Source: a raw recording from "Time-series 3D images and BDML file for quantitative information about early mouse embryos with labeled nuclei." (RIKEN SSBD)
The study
Fifteen living ICR mouse embryos with fluorescent histone H2B were imaged in 3D every 10 min for about 3.5 days from the pronuclear stage, to develop a method for segmenting nuclei. Eleven carry H2B-mRFP1; four, imaged under different conditions, carry H2B-mCherry.

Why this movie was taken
It is one of the eleven H2B-mRFP1 recordings, not chosen for any particular event. It shows one preimplantation embryo (Jcl:MCH(ICR)) in culture, by confocal fluorescence with a 20x oil lens; no treatment is recorded. Grey is H2B-mRFP1, marking chromatin (nuclei, mitotic chromosomes, polar-body chromatin); cell outlines are unlabelled. Single panel, field 96 x 106 µm, 0.2 µm per pixel after 4x enlargement. There are 11 frames, 8 h 20 min apart, from 0 h to 83 h 20 min after imaging began; times are inferred from file numbers, and time since fertilisation is unknown. Only every 50th time point is present, so whole divisions can fall between frames and single nuclei cannot be reliably followed. Each frame is a lightly smoothed maximum projection of 51 planes 1.75 µm apart, so nuclei at different depths can overlap. Contrast is fixed (gamma 0.55, brightest spots clipped), without bleaching or drift correction.

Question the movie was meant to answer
How do the number, size, shape, brightness and arrangement of the labelled chromatin objects compare from frame to frame, and which can be distinguished as separate nuclei?

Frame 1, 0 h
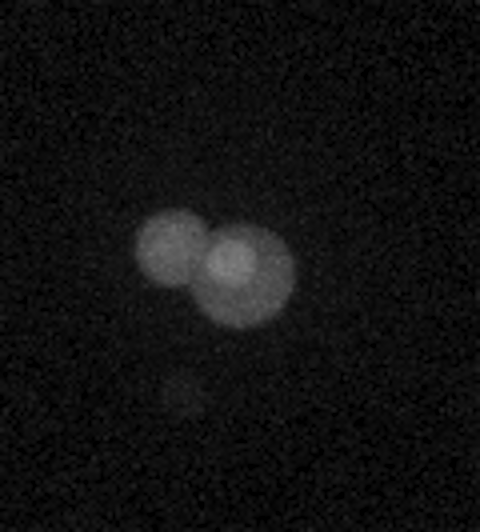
This is a one-cell mouse embryo, still holding its two parental genomes in separate pronuclei. H2B-mRFP1 incorporates into nucleosomes, so it reports chromatin, while the cytoplasm and cell outline stay dark. Normally the pronuclei replicate their DNA while moving together near the cell centre. Their envelopes then break down and the chromosomes enter the first mitosis. Cleavages without overall growth follow, with zygotic genome activation mainly at the two-cell stage in mouse, then compaction and formation of a blastocyst with trophectoderm and inner cell mass. The recording asks how many separate nuclei can be distinguished as this proceeds, and how their size, brightness and arrangement change.

Two round, smooth-edged nuclei, about 15 and 20 µm across, lie against each other in projection. Their diffuse, even label indicates decondensed interphase chromatin with intact envelopes, so mitosis has not begun. In mouse the larger pronucleus is usually paternal, but no marker here confirms parentage. A disc roughly 10 µm wide and about twice as bright as its surroundings lies wholly within the outline of the larger pronucleus. It may be reporter gathered in a nucleolar precursor body: overexpressed H2B can collect in nucleoli of cultured cells (PMC6165600), and another embryo of this series shows a similar disc inside its larger pronucleus that is not seen once the zygote is in anaphase. Polar-body chromatin at another depth remains possible. The faint patch farther away is probably a polar body. The objects therefore do not equal a cell count.

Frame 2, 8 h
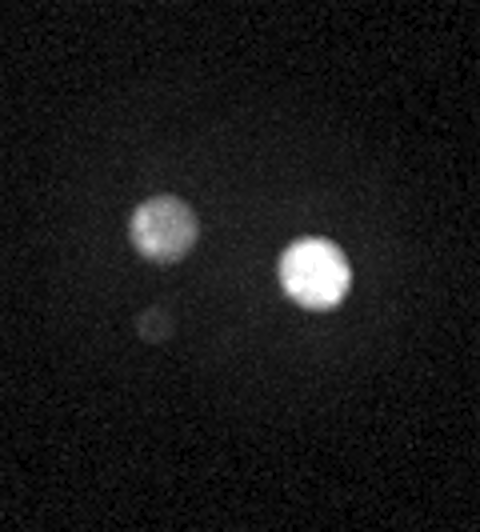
The zygote has very probably completed its first mitosis and is now a two-cell embryo. Two separate nuclei of nearly equal size, about 14 and 15 µm across, lie roughly 30 µm apart in projection. Pronuclei that had merely drifted apart would not be expected to become so similar in size. Both nuclei are round with intact-looking edges, so the daughters are back in interphase; breakdown, metaphase and cytokinesis fell between frames.

H2B-mRFP1 signal has risen in both, probably through continued synthesis and incorporation of the fusion protein, plus chromatin packed into smaller nuclei. Brighter patches in the dimmer nucleus suggest heterochromatin gathering, which other work describes around nucleolar precursor bodies in early cleavage (PMC7348780). The brightness mismatch between likely sisters could reflect depth or unequal reporter supply, not necessarily different DNA content.

The faint 8 µm object persists, supporting its reading as a polar body. The bright disc once within the outline of the larger pronucleus is gone, as expected of a nuclear body taken apart when the pronuclear envelope broke down; a second polar body hidden by one of the bright nuclei is still possible.

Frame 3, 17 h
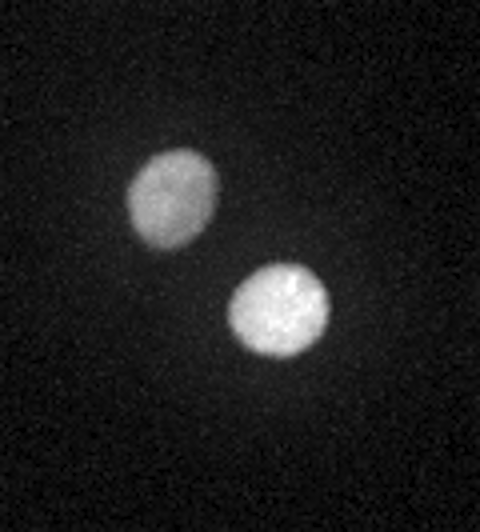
The embryo stays at the two-cell stage, with both blastomeres in interphase and their nuclei enlarging. Each nucleus has swollen from 14–15 µm to roughly 18–20 µm across; if they are near-spherical, volume has more than doubled. Nuclear import of protein and chromatin decompaction probably drive this growth, alongside DNA replication. In other mouse embryos, the two-cell stage includes a long G2 and the major wave of genome activation, but H2B cannot show transcription or cell-cycle phase.

The dimmer nucleus keeps almost the same mean brightness while its volume more than doubles, so it has probably gained labelled histone, as expected if new nucleosomes are being assembled during replication; a change of depth could contribute. The brighter nucleus is now much less saturated and finely mottled, which fits histone spread through a larger volume. The dimmer one's patches have softened into a more even label, and the mismatch between the probable sisters persists.

Their projected spacing remains about 30 µm, but the line joining them has turned roughly 30°, probably through whole-embryo rotation. The presumed polar body is no longer distinguishable; it may have faded, degenerated or become hidden behind a nucleus.

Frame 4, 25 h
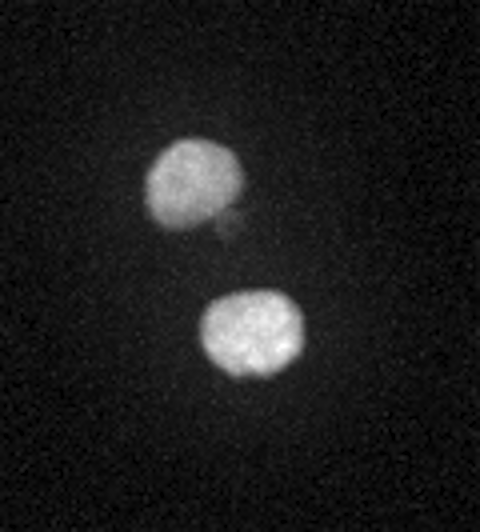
The embryo is still at the two-cell stage, most likely in its long G2, with both blastomeres in interphase. Nuclear growth has levelled off: each nucleus remains about 18–21 µm across, so most of the swelling after the first mitosis was over by 17 h. At least 17 h as two cells is not in itself an arrest, since the mouse two-cell cycle commonly lasts close to 20 h.

The brighter nucleus has become flatter and coarsely patchy, with a small notch in its edge. This could be chromatin reorganising before mitosis, but no separate condensed chromosomes are visible, so prophase is not established. The other nucleus stays finely textured, and the brightness mismatch persists.

The pair has turned roughly another 20° at nearly unchanged spacing, fitting continued whole-embryo rotation. A faint object about 6 µm wide now sits beside the dimmer nucleus. It is probably a polar body uncovered by that rotation, favouring concealment over loss at 17 h, though a micronucleus cannot be excluded.

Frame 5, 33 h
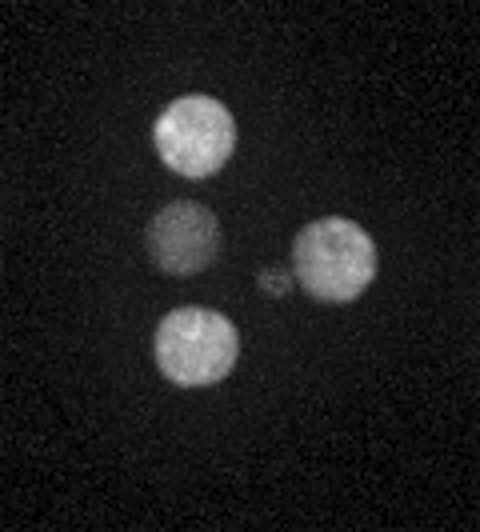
The embryo has completed its second cleavage and is now at the four-cell stage: both blastomeres have divided, leaving four separate, round interphase nuclei. Three are about 16–17 µm across and the fourth, dimmer one about 15 µm, all smaller than the 18–21 µm parents, as expected when replicated chromatin is shared between daughters. Both mitoses fell between frames, so their order and the sister pairs are unknown. The coarse patches at 25 h could have been an approach to mitosis, but this does not establish prophase then.

The dim, evenly labelled nucleus probably lies deeper in a roughly tetrahedral arrangement. Three bright nuclei and one dim, rather than two and two, give little support to simple inheritance of the two-cell brightness mismatch. The brighter nuclei carry compact patches, probably heterochromatin, and one has a label-poor hollow that may be a nucleolar region.

The 7 µm faint, ring-like object remains most likely a polar body, not a fifth blastomere nucleus.

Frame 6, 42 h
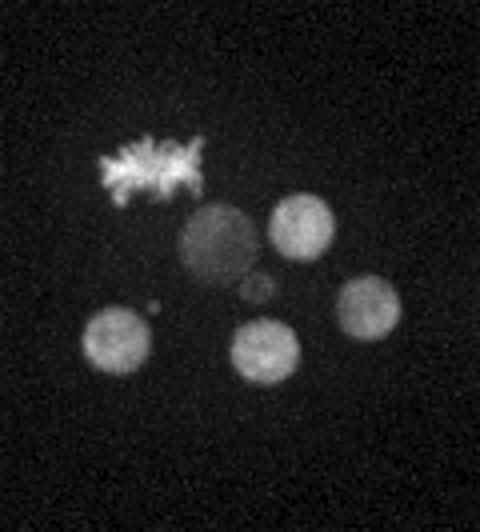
The embryo is partway through its third cleavage, with its blastomeres dividing asynchronously. Four round interphase nuclei, about 13–14 µm across, are probably the daughters of two divided blastomeres. A third blastomere is in mitosis: its chromatin is a bright, compact band about 20 µm long, with chromosome arms projecting from both sides. This fits late prometaphase or metaphase, with the plate seen roughly edge-on before the sister chromatids separate.

The large, dim nucleus, about 16 µm across, is probably the fourth blastomere, still in interphase and likely the dim nucleus seen at 33 h. Its continued dimness fits a deep position, although two overlapping deep nuclei cannot be excluded. The best count is therefore six cells, one of them mitotic. Such asynchrony is normal in mouse cleavage.

The 7 µm ring-like object persists, supporting its polar-body identity. A new 3 µm body beside one small nucleus could be a micronucleus from a missegregated chromosome or a polar-body fragment.

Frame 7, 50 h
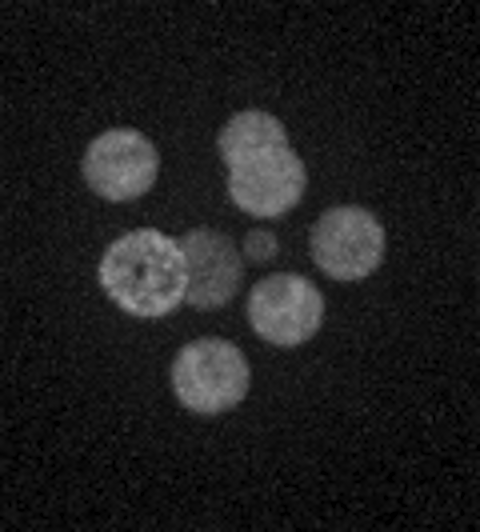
The embryo has very probably finished its third cleavage and is now at the eight-cell stage: eight nuclei can be distinguished, one pair only by the waist where they overlap. The metaphase blastomere has left mitosis, and the late, dim one has probably divided too, although both divisions fell between frames. A deep, dim nucleus about 16 µm across remains, so an undivided fourth blastomere plus one early fourth-round division could also give eight.

Most nuclei have grown from 13–14 to about 15 µm, as expected when they import protein and replicate DNA during interphase. Their weaker signal fits label spread through more volume, with bleaching or depth possible.

One nucleus, about 18 µm across, has become coarsely granular with a bright rim and a label-poor hollow, probably nucleolar. It may be in late G2 or early prophase, ahead of the others, but no separate chromosomes are visible. Compaction usually begins at this stage; H2B cannot show it. The presumed polar body persists, while the 3 µm body is no longer distinguishable.

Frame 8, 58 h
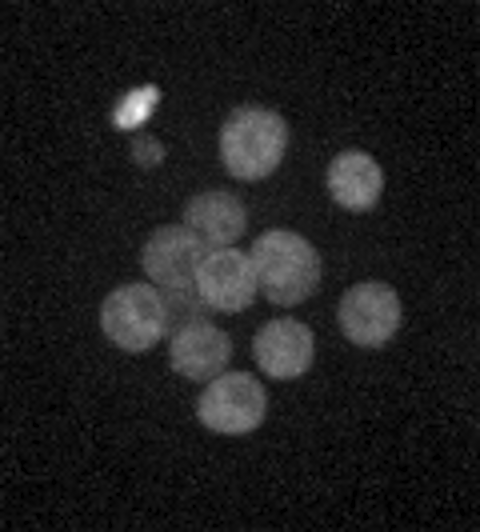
The embryo is moving through its fourth cleavage, from eight cells toward sixteen, with its blastomeres again out of step. Twelve interphase nuclei can be distinguished, one only as a very dim patch among overlapping neighbours, plus one compact chromatin bar about 11 × 5 µm, giving a best count of 13 chromatin sets. From eight cells, that would fit five divisions completed.

Most nuclei are now about 12–13 µm across, as expected of daughters. Two are nearer 14–15 µm and may be undivided, although one of them could be two overlapping nuclei. The granular 18 µm nucleus is gone, fitting division but not proving it.

The bar is several times brighter than the interphase nuclei, smooth-edged and slightly two-lobed. It could be a metaphase plate seen edge-on or one telophase set, but it is much shorter than the plate at 42 h and shows no chromosome arms, so arrested or pyknotic chromatin is as likely. The presumed polar body now lies beside it at the periphery, suggesting rotation or displacement. Interphase brightness is only slightly lower than at 50 h, while the smaller nuclei hold roughly 60% as much projected label, as expected when replicated chromatin is shared between daughters. This division normally generates the first inner cells, but projection cannot show which these are.

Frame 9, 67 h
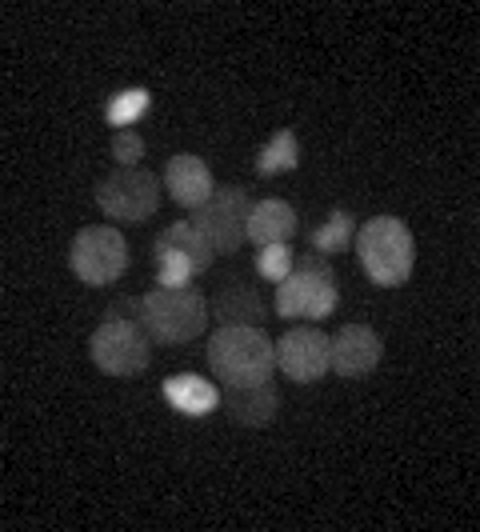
The embryo has passed the 16-cell stage and is in its fifth cleavage, with several blastomeres in mitosis. About 17 interphase nuclei can be distinguished, some only as dim patches among overlapping neighbours. Some are just 9–11 µm across, fitting recent daughters; others, at 12–14 µm, may be yet to divide.

Two ragged, similar chromatin masses lie about 19 µm apart, parallel and both elongated across the line joining them, so they are probably sister sets in late anaphase or telophase. Two compact 7 µm masses, equally far apart, also lie across their joining line and match in brightness, so they are probably a second such pair. One bright, lobed mass among the interphase nuclei could be entering mitosis or be two nuclei overlapping.

The compact chromatin beside the presumed polar body persists with nearly the same size, tilt and label content, far longer than a normal mitosis should last, so arrested or pyknotic chromatin is the likelier reading. A new smooth, bright oval, about 11 × 8 µm, lies at the opposite edge of the embryo. It could be a metaphase plate seen obliquely or another cell with abnormally condensed chromatin; it shows no chromosome arms. The count is therefore about 20–23 chromatin sets, excluding the presumed polar body. Inner-cell identity and any cavity remain unresolved.

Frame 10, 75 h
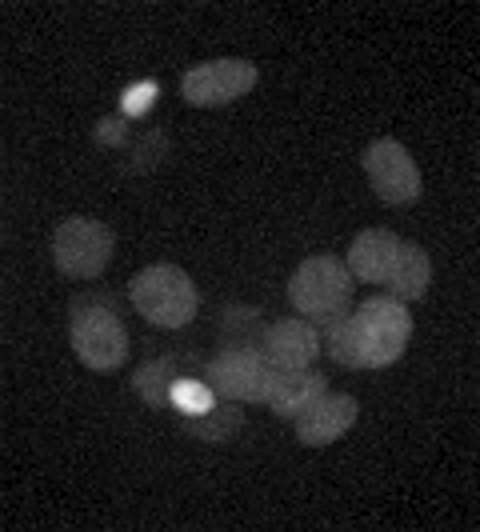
The embryo is most likely becoming a blastocyst, with fluid opening a cavity to one side. A nucleus-free region roughly 30–38 µm across has replaced the crowded centre, while most nuclei gather on the opposite side and the whole nuclear array has widened from about 69 to 77 µm. Two nuclei bordering the gap are elongated along the embryo's edge, about 14–15 × 10 µm, as expected of stretched trophectoderm. In mouse, trophectoderm drives this by pumping sodium across a tight-junction-sealed epithelium, so water follows. Fluid is unlabelled here, and deep, dim nuclei could be missed within the gap.

The paired anaphase-like sets are gone, presumably reformed as interphase nuclei. About 18–20 interphase nuclei can be distinguished, a minimum given overlap. The clustered nuclei may include inner cell mass, but H2B cannot assign fate.

The smooth oval has probably persisted, shrinking slightly to 9 × 6.5 µm, and the condensed body beside the presumed polar body also remains. Two bodies staying condensed for over 8 h fit arrested or pyknotic chromatin better than normal mitosis. Interphase nuclei have dimmed markedly, whereas the two bodies keep most of their label, so bleaching alone is an unlikely cause; unlabelled new histone diluting the reporter in cycling cells probably contributes, with depth possible.

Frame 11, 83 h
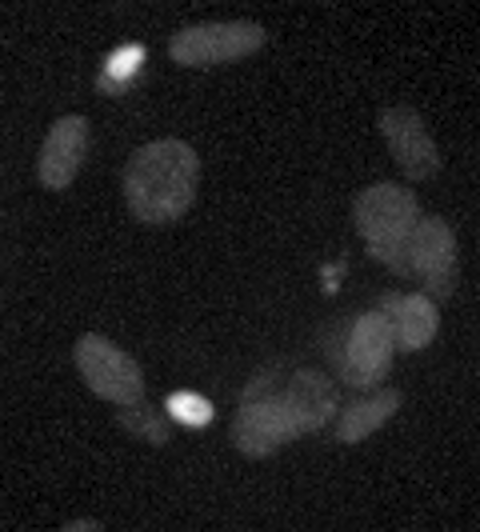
The embryo is now most likely an expanded blastocyst, its fluid cavity stretching the outer cells. The nuclear array has widened from about 77–78 to 84–87 µm, and the sparse region has grown to roughly 50–60 µm. Around it, nuclei lie flattened along the embryo's edge, the longest now about 19 × 8 µm, as expected of mural trophectoderm. The large oval nucleus over the cavity, about 15 × 17 µm, is probably another flattened one seen face-on.

Most other nuclei form an overlapping crescent opposite, probably inner cell mass with overlying polar trophectoderm, though H2B cannot assign fate. About 15–17 interphase nuclei can be distinguished; overlap makes this a minimum, so it does not establish cell loss.

A new cluster of tiny chromatin pieces beside the crescent suggests nuclear fragmentation, probably apoptosis, which is common in mouse blastocysts. Both condensed bodies persist without separating, strengthening the arrested or pyknotic reading. The object at the field edge is probably from a neighbouring embryo.

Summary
A mouse embryo divides its large egg into smaller cells without overall growth, then forms a blastocyst as its outer epithelium pumps fluid inward. Here the zygote held two pronuclei at 0 h and was a two-cell embryo by 8 h. Its nuclei swelled from 14–15 to 18–21 µm, apparently gaining labelled histone, and remained in interphase at 25 h, consistent with the long mouse two-cell cycle. Four nuclei were present at 33 h. The third cleavage was asynchronous at 42 h, with one blastomere in late prometaphase or metaphase beside interphase cells, and eight nuclei were present at 50 h. Fourth and fifth cleavages were under way at 58 and 67 h, with two probable anaphase or telophase pairs at 67 h, and daughter nuclei became smaller. By 75 h nuclei had gathered around a widening nucleus-free space. By 83 h flattened nuclei lined it opposite a crowded crescent, most likely an expanded blastocyst with mural trophectoderm stretched by cavity pressure. Fluid, cell borders and fate were unlabelled, so cavity and lineage are inferred from nuclear arrangement.

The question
Partly answered. Nuclei are clearly separate from 8 to 33 h: two, two, two, then four. At 0 h two pronuclei are distinct; a brighter disc within the outline of one may be a nucleolar body holding reporter or an overlying polar body. The counts are about six at 42 h, one mitotic, and eight at 50 h. Overlap then limits counting: about 13 sets at 58 h, 20–23 at 67 h, and minimum interphase counts of 18–20 at 75 h and 15–17 at 83 h. Interphase nuclei become smaller through cleavage and many elongate in the blastocyst. Their brightness rises by 8 h and later falls. From 58 to 83 h it more than halves, while the condensed body beside the presumed polar body keeps its label, so bleaching alone is unlikely; dilution probably contributes, though depth is not excluded. Arrangement changes from scattered to clustered, then to a ring with a crescent.

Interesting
1. Two condensed chromatin bodies persist, one probably from 58 h and the other from 67 h, through 83 h without visibly separating. They could be cells arrested in mitosis or dying and excluded from the blastocyst. Persistence is fairly sure, cause uncertain. Another embryo of the series also carries several bright compact bodies at its last time points, so this may not be unique. The 10-min series would show their origin; phospho-H3, cleaved caspase-3 and membrane labels would separate the explanations.

2. A 3 µm chromatin body beside a nucleus at 42 h may be a micronucleus from a missegregated chromosome, and the fragments at 83 h may be apoptotic. In H2B-mCherry mouse embryos, micronuclei formed by the third mitosis lowered the chance of reaching blastocyst without always preventing it (PMC6972754). A link between the two objects here is speculation. Tracing the intermediate 3D frames, then lamin and caspase staining and single-cell sequencing, would test it.

3. The cavity apparently opened with only about 20 distinguishable nuclei. That need not be early: wild-type mouse embryos begin lumen formation after the first cleavages of the fifth wave, so before all cells reach 32. Maternal-zygotic Myh9 mutants with less than half the normal cell number open their lumen without delay, which suggests timing is not set by cell number (PMC8096435). Another embryo of this series shows visibly more, smaller nuclei at 75 h, so this one may be genuinely cell-poor. Confidence is low because nuclei overlap. Full 3D counts across all fifteen embryos would test it, with a membrane or fluid marker timing cavity opening.

